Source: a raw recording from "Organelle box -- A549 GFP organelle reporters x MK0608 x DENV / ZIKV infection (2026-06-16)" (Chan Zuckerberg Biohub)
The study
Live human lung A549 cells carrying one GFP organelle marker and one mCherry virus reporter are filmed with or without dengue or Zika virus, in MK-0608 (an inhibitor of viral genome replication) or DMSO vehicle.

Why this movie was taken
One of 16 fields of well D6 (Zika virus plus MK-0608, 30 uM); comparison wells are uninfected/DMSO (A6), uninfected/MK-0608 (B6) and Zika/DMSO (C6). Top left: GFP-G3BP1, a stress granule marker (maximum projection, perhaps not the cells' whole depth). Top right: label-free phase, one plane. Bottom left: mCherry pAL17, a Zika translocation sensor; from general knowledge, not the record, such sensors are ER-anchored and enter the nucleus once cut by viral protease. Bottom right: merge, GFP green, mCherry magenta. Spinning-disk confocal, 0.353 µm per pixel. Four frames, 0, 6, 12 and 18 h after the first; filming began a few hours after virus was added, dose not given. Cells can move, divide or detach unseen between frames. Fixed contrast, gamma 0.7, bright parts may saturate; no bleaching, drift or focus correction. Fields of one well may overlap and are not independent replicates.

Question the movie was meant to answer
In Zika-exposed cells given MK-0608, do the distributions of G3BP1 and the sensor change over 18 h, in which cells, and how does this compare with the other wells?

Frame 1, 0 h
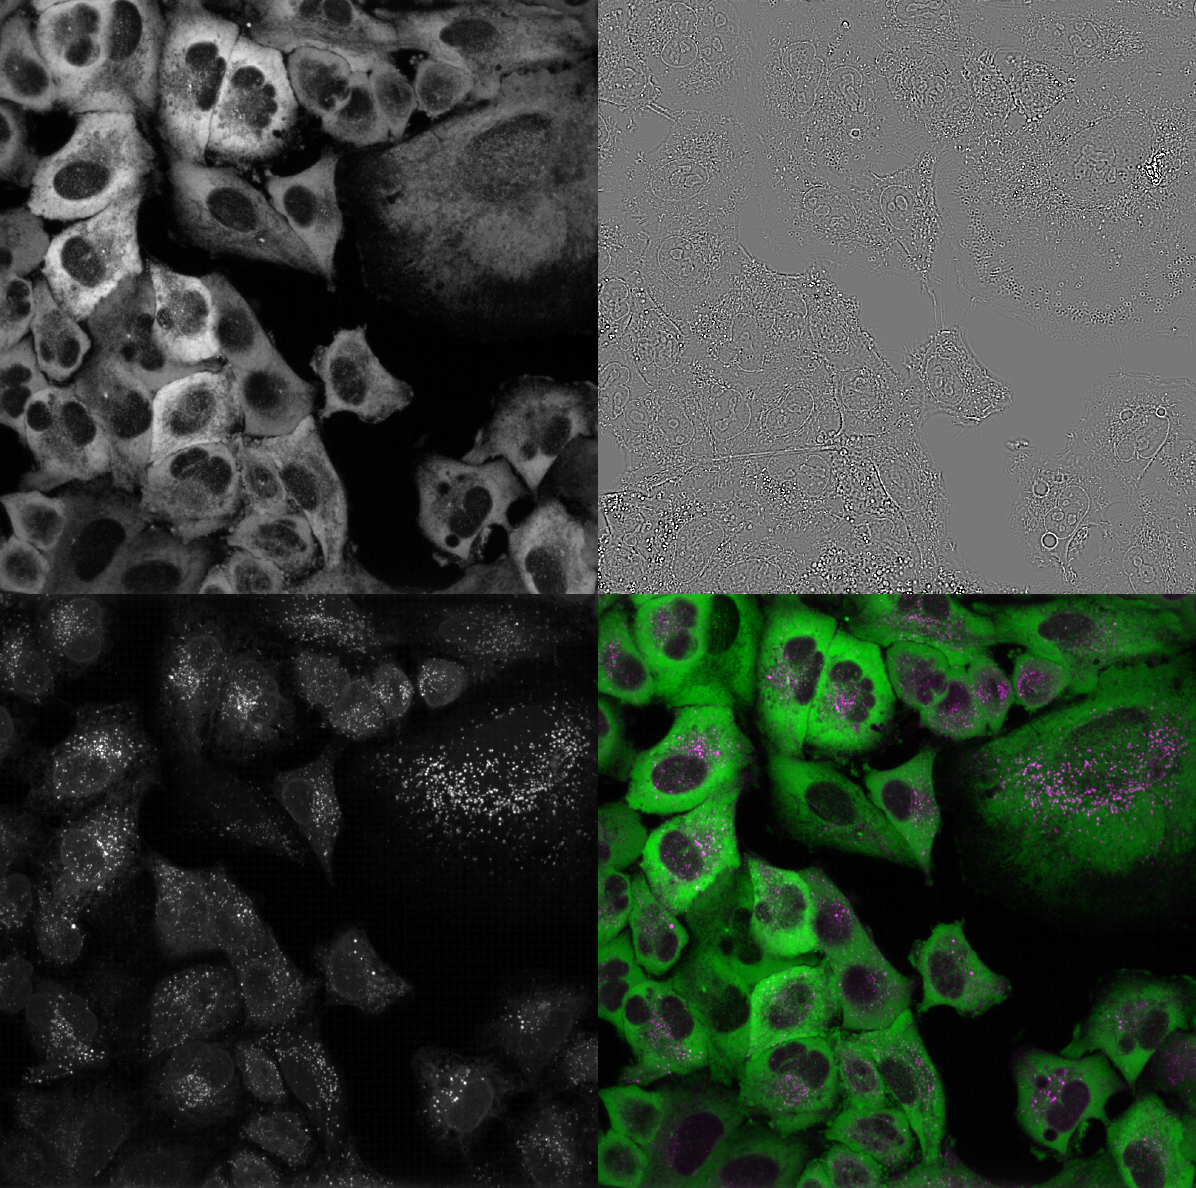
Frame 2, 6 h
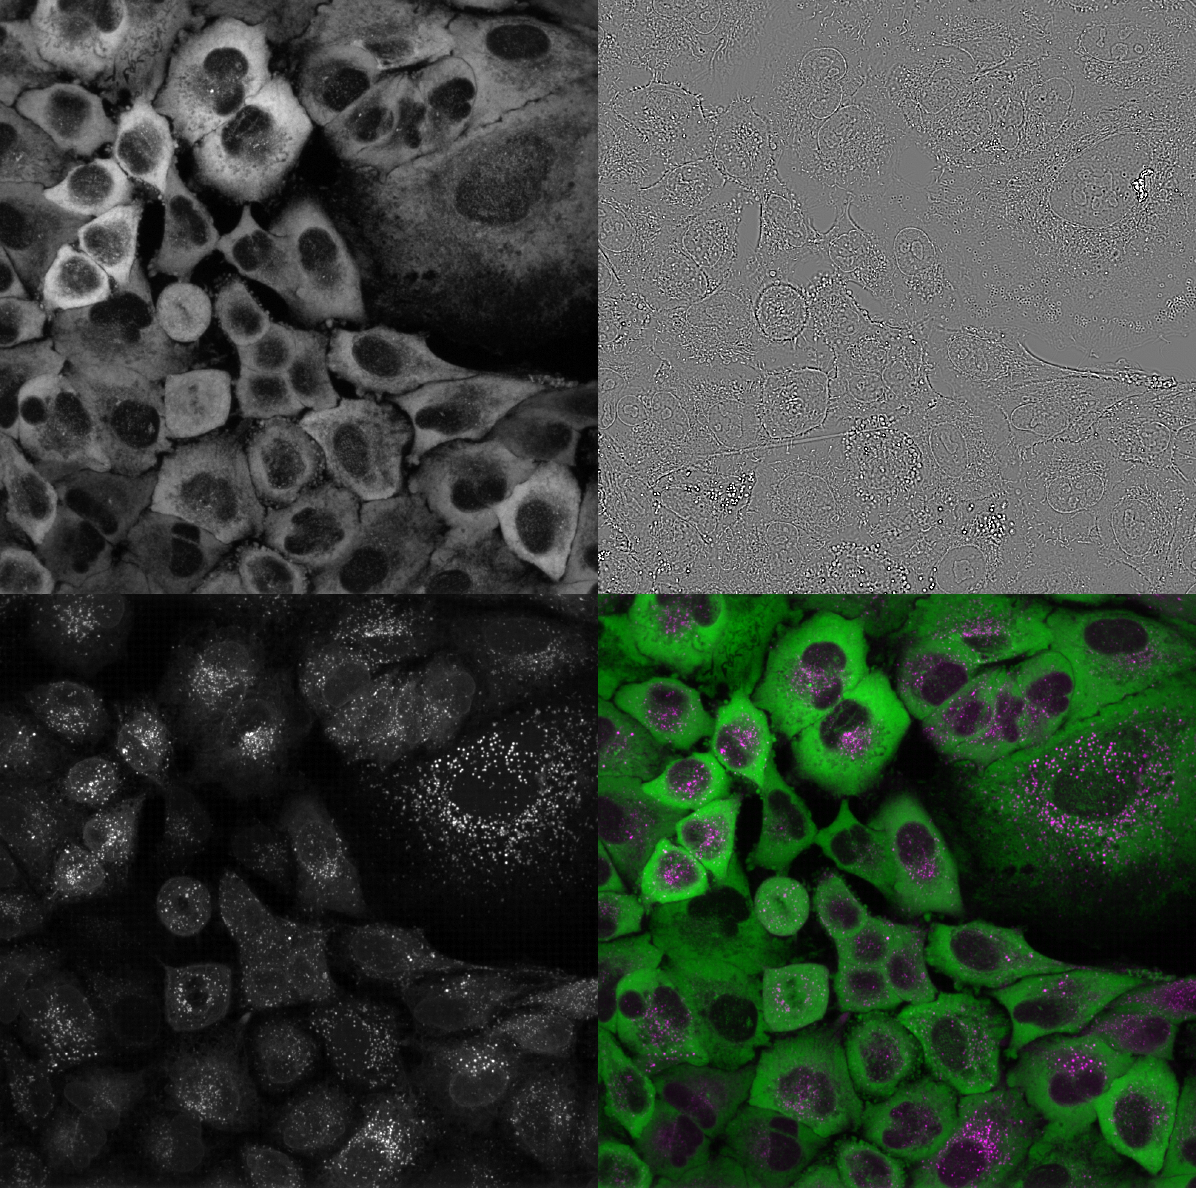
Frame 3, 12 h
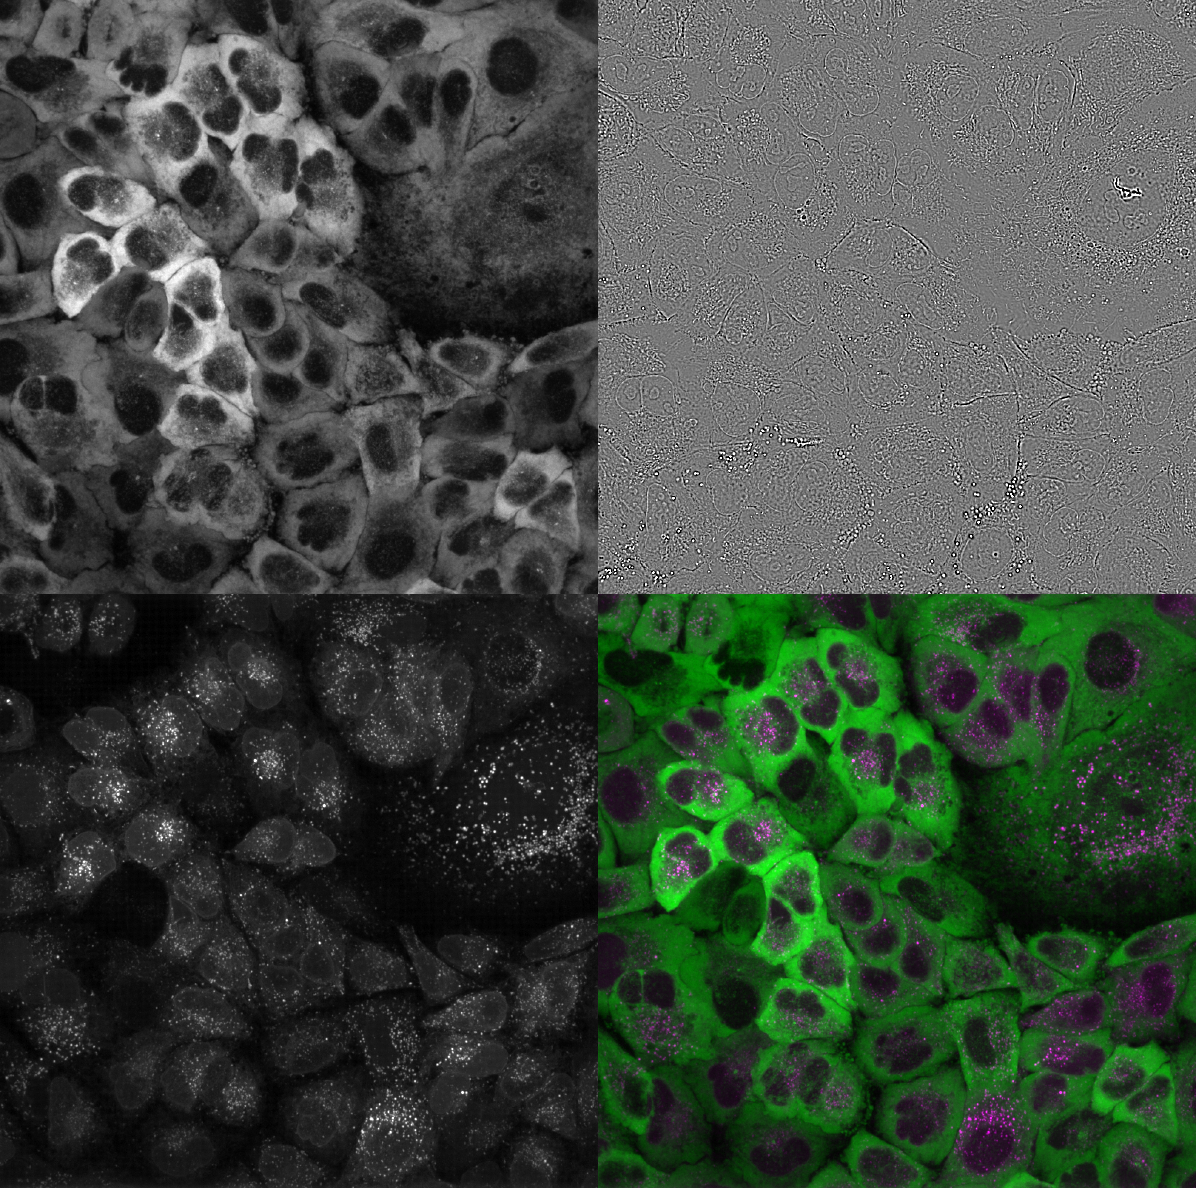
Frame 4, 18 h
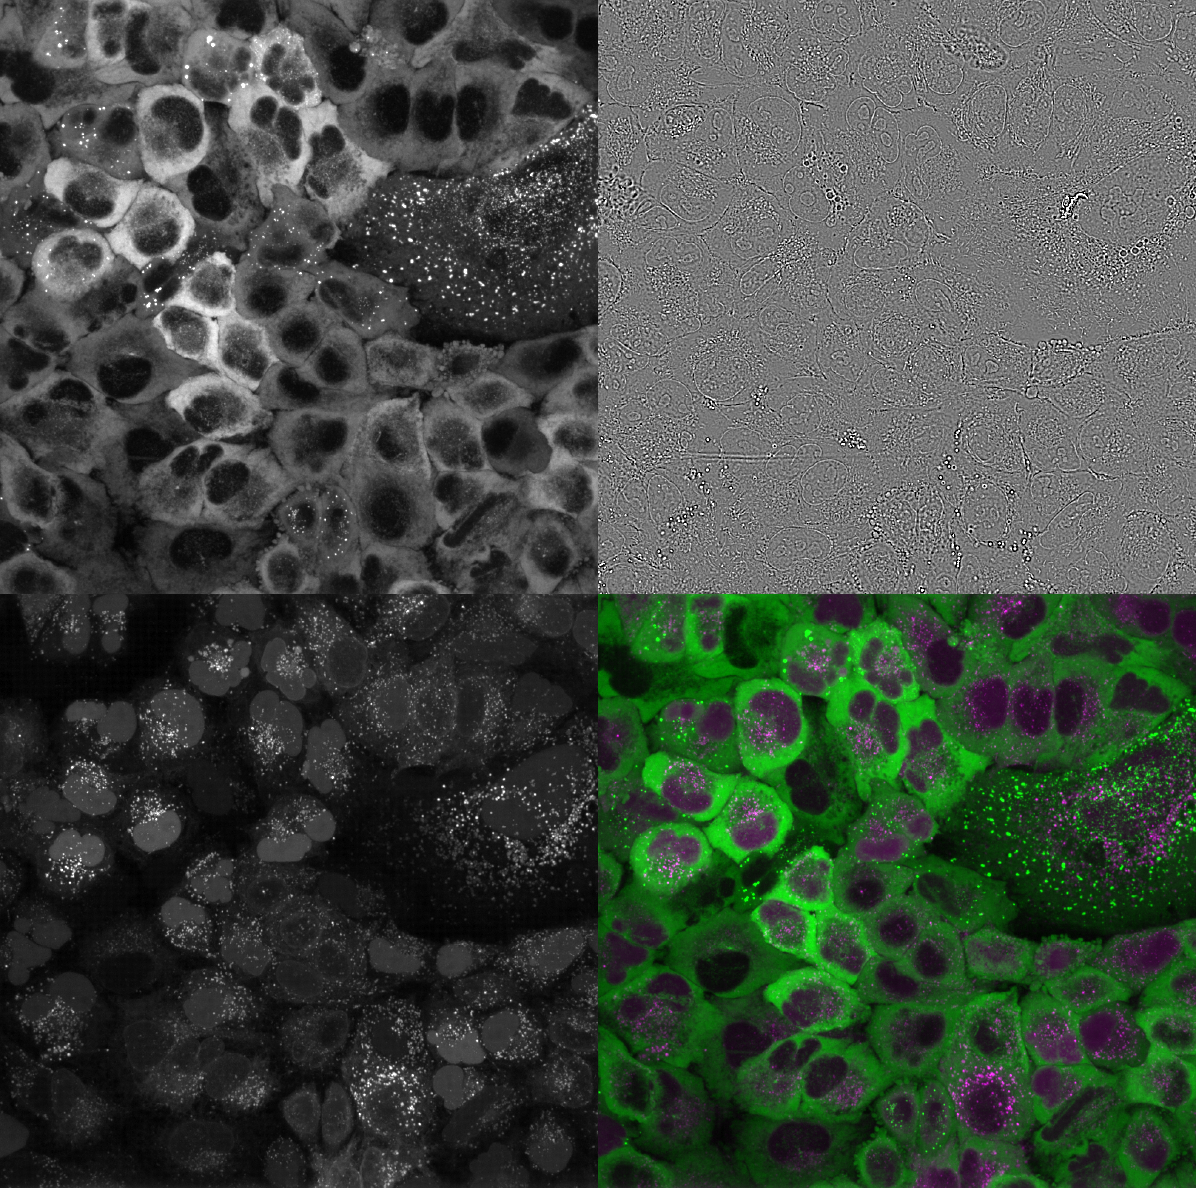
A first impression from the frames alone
The brightest G3BP1 cells are not the ones that condense it most. At 18 h the most complete granule formation is in the giant cell and in thin, weakly G3BP1-positive neighbours. Several of the brightest G3BP1 cells have sensor-filled nuclei yet keep G3BP1 smooth. A few bright cells do carry some granules. From other work, high G3BP1 favours condensation, so a pure expression effect would predict the reverse. Weak expressers may be further along in infection, or have lost diffuse G3BP1 into granules; bright cells may suppress granules, or a bright background may hide small ones. This goes beyond the noted one-way overlap, because it asks which sensor-positive cells condense G3BP1.

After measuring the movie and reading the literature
G3BP1 brightness did not predict which cells granulate
In Zika-exposed lung cells given a replication inhibitor, 22 of 192 counted cells had bright G3BP1 granules at 18 h, and these were not reliably the dimmer or the brighter cells, so the contrast noticed in one field is not shown as a rule, although too few granule cells were counted to exclude a moderate effect.

The tests that would decide this were not run: G3BP1 level before granules form for every cell, blind scoring in all 16 fields, and a TIA1 stain. What follows uses level at 18 h, hand calls that were not blind, and one well per condition.

Does a cell's G3BP1 supply decide whether it condenses it in Zika-exposed culture? In this field the first reader's picture is there in outline. The giant cell and several dim cells carry granules, and seven very bright cells look smooth, five of them with above-median nuclear sensor. The giant's granule share rises from 0.07 to 0.29 as its diffuse signal falls by a fifth. But bright cells 9 and 26 also form granules.

Counting does not support a rule. Across four D6 fields, 7/66 dim, 6/64 middle and 9/62 bright cells are positive; in the half with more nuclear sensor, 4/31, 3/31 and 5/29. C6 gives 7/21, 9/20 and 11/20. The adjusted effect in D6 is 0.10 per SD (-0.49 to 0.65), so 22 positives cannot exclude a moderate effect either way.

Some measurements lean towards the reader: three dim positive cells were uncounted, the brightest decile has 2/22, and D_6_15 high-sensor cells run 2/7, 1/7, 0/7. Others lean the opposite way: C6 positives have more total G3BP1 (p=0.013), and among them granule number rises with level (rho 0.50). In D6 positives number does not change. In both wells the condensed share is larger in dim cells (rho -0.51, -0.54), mostly because the pool is smaller.

Could the imaging produce the contrast? Partly. Maximum projection keeps the brightest plane, so puncta stand out over thin, dim cells, and diffuse brightness mixes expression with cell thickness and may miss depth. Size reduction loses small granules. Typical synthetic granules were recovered equally at all brightness levels on flat cytoplasm, but faint, edge and perinuclear ones were not tested successfully. Neighbour signal enters the rings, and red objects also exist in uninfected B6, so they do not prove infection.

Granules are associated with virus in the movies opened: present in all five Zika movies, 0/53 cells in the one uninfected movie. The cause is untested. Uneven dsRNA responses are a candidate: nuclear sensor goes with granules in C6 (p=0.0005) but not in pooled D6 (p=0.20). The nearest paper opened, PMC7008361, shows small G3BP1 RNase L-dependent bodies in dsRNA-treated A549. Little is left as new: a null comparison in two wells.

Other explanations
1. Bright cells suppress condensation. FOR: seven smooth bright cells here; brightest decile 2/22. AGAINST: brightest third 9/62 v dimmest 7/66. Not tested mechanistically. 0.08.
2. Granules hidden on bright background. AGAINST: amplitude-0.3 granules recovered equally at all levels; not excluded for faint, edge or perinuclear granules. 0.04.
3. Depletion makes granule cells look dim. FOR: giant diffuse 0.089 to 0.071, cell 9 ratio 0.80-0.83. AGAINST: giant already 0.084 at 0 h; positive cell 26 changed only 1.09/0.91; granule-free bright cells 0.57 to 1.26 in the same crude discs, so unresolved outside the giant. Plausible contributor in the giant; as the cause of an inverse rule 0.08.
4. Dim cells further along in infection. AGAINST: nuclear sensor tends to rise with G3BP1 level (rho 0.51 main, 0.55, 0.40, 0.13 other D6, -0.02 C6); but uninfected B6 also gives 0.32, so this is partly expression, thickness or crosstalk and a poor infection clock. 0.05.
5. High G3BP1 promotes granules. FOR: positive point estimates (0.10 D6, 0.28 C6), C6 total and granule number. AGAINST: both coefficient intervals span zero. 0.15.
6. RNase L-dependent bodies, not stress granules: fits small round dots, untestable without TIA1. About 0.4, independent of the above.

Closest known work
Nearest opened: PMC7008361 (passages). A549, poly(I:C): small punctate G3BP1 RNase L-dependent bodies in wild type, stress granules in RNase L knockouts; RLBs in 87% of wild-type cells. Same: A549, small G3BP1 dots. Different: dsRNA, not Zika; passages read do not rank cells by G3BP1 level.
PMC8177694 (passages): dengue-infected A549 activate RNase L in most but not all cells. Different: no G3BP1 level in passages read.
PMC10653888 (passages): Zika/dengue A549, PKR-dependent eIF2alpha phosphorylation after 12 h, peak 24 h. Different: no granule result in passages read.
PMC6613768 (passages): Zika redistributes stress granule proteins without changing abundance, disrupts arsenite granules. Different: fixed cells, not sorted by level in passages read.
PMC10830107 (passages): Zika RNA prone to G3BP1-dependent condensation. Different: knockouts in passages read.
PMC11096359 (passages): poly(I:C) gives large stress granules and small RLBs in U2OS; TIA separates them.
Abstract only: PMC5531678 (Zika inhibits stress granules), PMC13036192 (G3BP1 overexpression alone can drive granules).
Left as new: only a non-significant per-cell comparison of GFP-G3BP1 level and granules under Zika, one well per condition.

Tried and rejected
GFP watershed segmentation: wrong boundaries. Top-hat and directional counters: edge hits; replaced by hand calls, made not blind to brightness. Per-cell 12 to 18 h points: misplaced, unused; only the giant box is kept from a check. Whole-cell discs: crude. Red objects are not proof of infection: B6 also gave 53, and some outlines sit partly on perinuclear puncta. Tracking every cell at 6 h spacing was not possible.

